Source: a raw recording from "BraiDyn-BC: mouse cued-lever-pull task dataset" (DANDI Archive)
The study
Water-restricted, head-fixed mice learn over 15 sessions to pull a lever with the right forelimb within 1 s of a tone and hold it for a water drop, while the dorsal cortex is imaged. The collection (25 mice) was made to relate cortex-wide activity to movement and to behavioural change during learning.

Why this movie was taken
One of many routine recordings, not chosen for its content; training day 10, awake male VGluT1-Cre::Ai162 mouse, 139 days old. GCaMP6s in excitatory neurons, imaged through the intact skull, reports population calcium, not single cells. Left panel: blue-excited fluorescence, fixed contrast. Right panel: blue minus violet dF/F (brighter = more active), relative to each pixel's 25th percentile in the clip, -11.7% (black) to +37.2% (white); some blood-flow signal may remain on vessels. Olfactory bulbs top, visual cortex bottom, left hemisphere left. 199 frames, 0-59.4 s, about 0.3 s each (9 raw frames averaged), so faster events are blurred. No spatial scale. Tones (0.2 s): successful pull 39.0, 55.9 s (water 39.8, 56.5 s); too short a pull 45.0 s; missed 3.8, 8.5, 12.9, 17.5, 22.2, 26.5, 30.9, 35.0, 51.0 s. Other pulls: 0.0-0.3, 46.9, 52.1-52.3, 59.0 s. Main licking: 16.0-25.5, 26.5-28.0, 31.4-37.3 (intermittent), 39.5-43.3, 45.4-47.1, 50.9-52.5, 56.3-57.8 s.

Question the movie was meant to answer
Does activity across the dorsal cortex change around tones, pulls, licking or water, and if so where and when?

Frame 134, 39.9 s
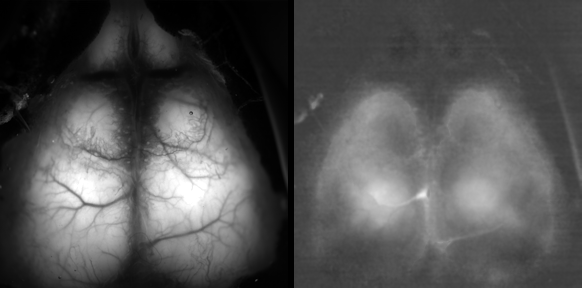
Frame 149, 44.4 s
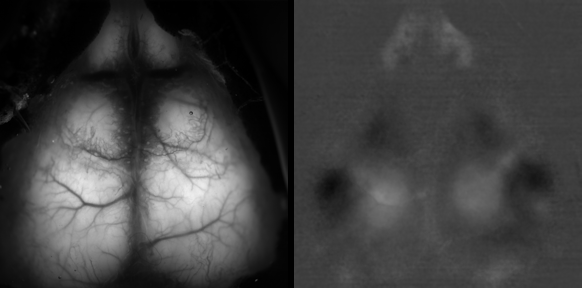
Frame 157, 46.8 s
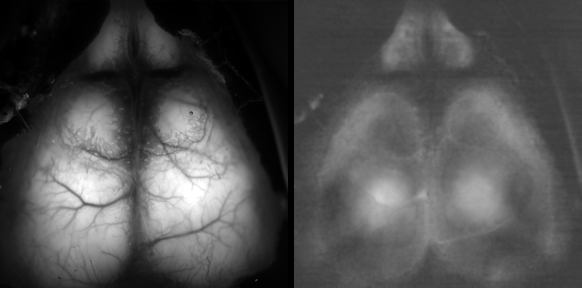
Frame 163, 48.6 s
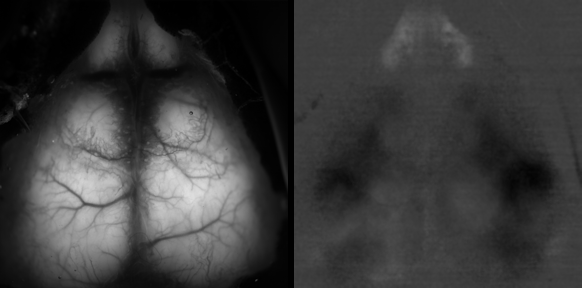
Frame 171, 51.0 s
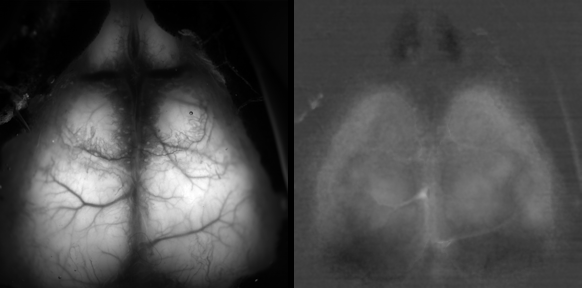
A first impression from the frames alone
All three tones that drew an in-window pull arrived in a lateral low; most missed tones did not. Seen in the frames and notes: the tones at 39.0, 45.0 and 55.9 s, the only ones followed by an in-window pull, arrive while lateral sensorimotor cortex is at or near a deep bilateral low (39.0 and 55.8 s frames; the 45.0 s low is in the notes). Many missed tones meet cortex already active, recovering or falling (8.5, 12.9, 17.5, 30.9, 51.0 s). The 3.8 s tone met only a shallow low. Inference: a quiet sensorimotor state may favour response to the cue, or the animal may hold still while waiting. Confounds: three responses, all late in the clip, and low body movement before them. Calcium decay after the previous movement could also set the level.

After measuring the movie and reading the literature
Answered tones met quiet cortex; so did misses
In this one-minute clip all 3 tones a mouse answered arrived as activity at the sides of its cortex was falling or low, but 2 of the 9 ignored tones did too, and once tone order and recent licking are allowed for no difference remains.

The test the claim needs, whether pre-tone activity separates answers from misses once prior behaviour and time are matched, came out against it as far as it could be run. Answered minus missed is -9.7% raw (p = 0.027), -2.1 after tone order (p = 0.25), -5.4 after recent licking (p = 0.12) and +1.3 after both (p = 0.70). Matching on body movement could not be run, because only 2 s means are available. With 12 tones this is a failure to separate, not proof of no effect.

What is seen: in the 0.5 s before the tone, all 3 answered tones met low lateral activity (-2.7, -4.8, -10.4%), and 7 of 9 misses met +2.8 to +11.7%. Two of 9 misses also met lows. The 30.9 s miss, described as recovering, averaged -9.9% and its rebound starts only in the frame beginning at the tone; the 51.0 s miss averaged -4.2%. The answered tones at 39.0 and 45.0 s came while activity was still falling, so the contrast fades over 1 s and 2 s (p = 0.11, 0.35), and a window 0.3 s earlier breaks the ranking. Visual cortex and the dorsal mean separate as well as lateral cortex.

Outcomes are blocked: eight misses, then 3 answers in 4 tones. All 4 late tones met a low, and the miss lies among the answers. Six of 8 lows began 1.2-1.6 s after licking stopped, and activity fell after 5 of 7 lick bouts. In three other task movies it fell after 28 of 31, but in the same mouse's day-9 movie after only 1 of 5. So a post-movement pause plus a change in engagement is my inference for this clip, not a shown cause.

Only 1 of 5 other movies contains missed tones. It points the same way (AUC 0.88, exact p = 0.11), but the answered tones met shallow levels, its lowest pre-tone level was a miss, and posterior areas reversed.

Could the processing make this? The lows are in the raw blue panel (r = 0.89-0.93), so the subtraction is an unlikely source, though blood absorption is not excluded. Clipping understates the deepest lows. The 0.3 s averaging matters for the two falling tones. The one-minute excerpt matters most: three answers, all late.

The source passages read do not test this. The nearest paper opened, Jacobs et al., already reports a small but significant fall in mean fluorescence before responded trials. Marrero et al. makes a similar claim by title but could not be opened.

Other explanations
1. A true pre-cue quiet or engaged state that favours responding (about 25%). For: 3 of 3 answered tones low; AUC 0.89 here and 0.88 in the day-9 movie; published decreases before responded trials. Against: 2 of 9 misses low; no difference after adjusting for order and licking; no separation among the 4 late tones; fades over 1-2 s; day-9 levels not deep and reversed in posterior areas. Engagement may itself produce the blocks, so adjusting for order can hide it.
2. Averaging: 0.3 s frames and a falling signal at 39.0 and 45.0 s (about 5%, for part of the effect). Shifting the window 0.3 s earlier breaks the ranking for 39.0 s, and separation is perfect only after the tone. A low of some depth remains at 55.9 s in every window.
3. Projection and haemodynamics (about 3%). The raw blue panel shows the same lows, but also carries blood absorption, so a blood contribution is not excluded.
4. Drift or bleaching (about 2%). The last third is lower (mean 1.8 vs 7.0, 5.6), but lows last seconds, recover to +20%, and equally deep ones occur early.
5. Task rule: a pull between trials delays the tone by 3-4 s, so tones follow pull-free lulls. Explains lows before tones, not hit versus miss.

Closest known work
Nearest opened: PMC7758730 (Jacobs et al. 2020, passages). Wide-field calcium imaging in mice doing visual and auditory tasks: before responded (Choice) versus Miss trials 3-6 Hz power is lower, globally and most in somatomotor cortex, and mean baseline fluorescence shows a small but significant decrease before Choice trials. Same: lower mean before responding, not limited to one area. Different: wheel task, enforced quiescence, many mice, main effect on fluctuation power. Left as new: only the tone-cued lever-pull setting, with 3 answered and 9 missed tones, and no effect that survives adjustment.
Not opened: Marrero et al. 2021, 'Global, Low-Amplitude Cortical State Predicts Response Outcomes in a Selective Detection Task in Mice' (PMC9070337, not in the open collection; title seen in the reference list of PMC13733777, opened by passages). Similar claim by title; contents not checked.
PMC11016285 (Hulsey et al. 2024, opened by passages): pupil and uninstructed movement predict minutes-long engaged and disengaged states; resembles the blocked misses, behaviour only.
PMC8324299 (opened by passages): movement-related activity across dorsal cortex; no pre-stimulus level versus miss test in those passages.

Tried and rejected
Single-frame reading of 30.9 s as recovering: rejected. Lateral specificity: rejected. Subtraction artefact: not supported, raw blue agrees. ROI placement: nine shifted ROIs give AUC 0.81-0.89; 30.9 s stays low in all. Longer or earlier windows: separation fades. Adjustment for tone order and licking: difference lost. Deep-low replication in the day-9 movie: not found. My own earlier claim that five lick bouts were each followed by a fall was a selection: it is 5 of 7, and it reverses in the day-9 movie (1 of 5). Matching on no licking for at least 1.1 s leaves three misses (+7.0, +9.1, -9.9), too few to decide. Not possible: load-sensor matching at 0.5 s, more sessions.

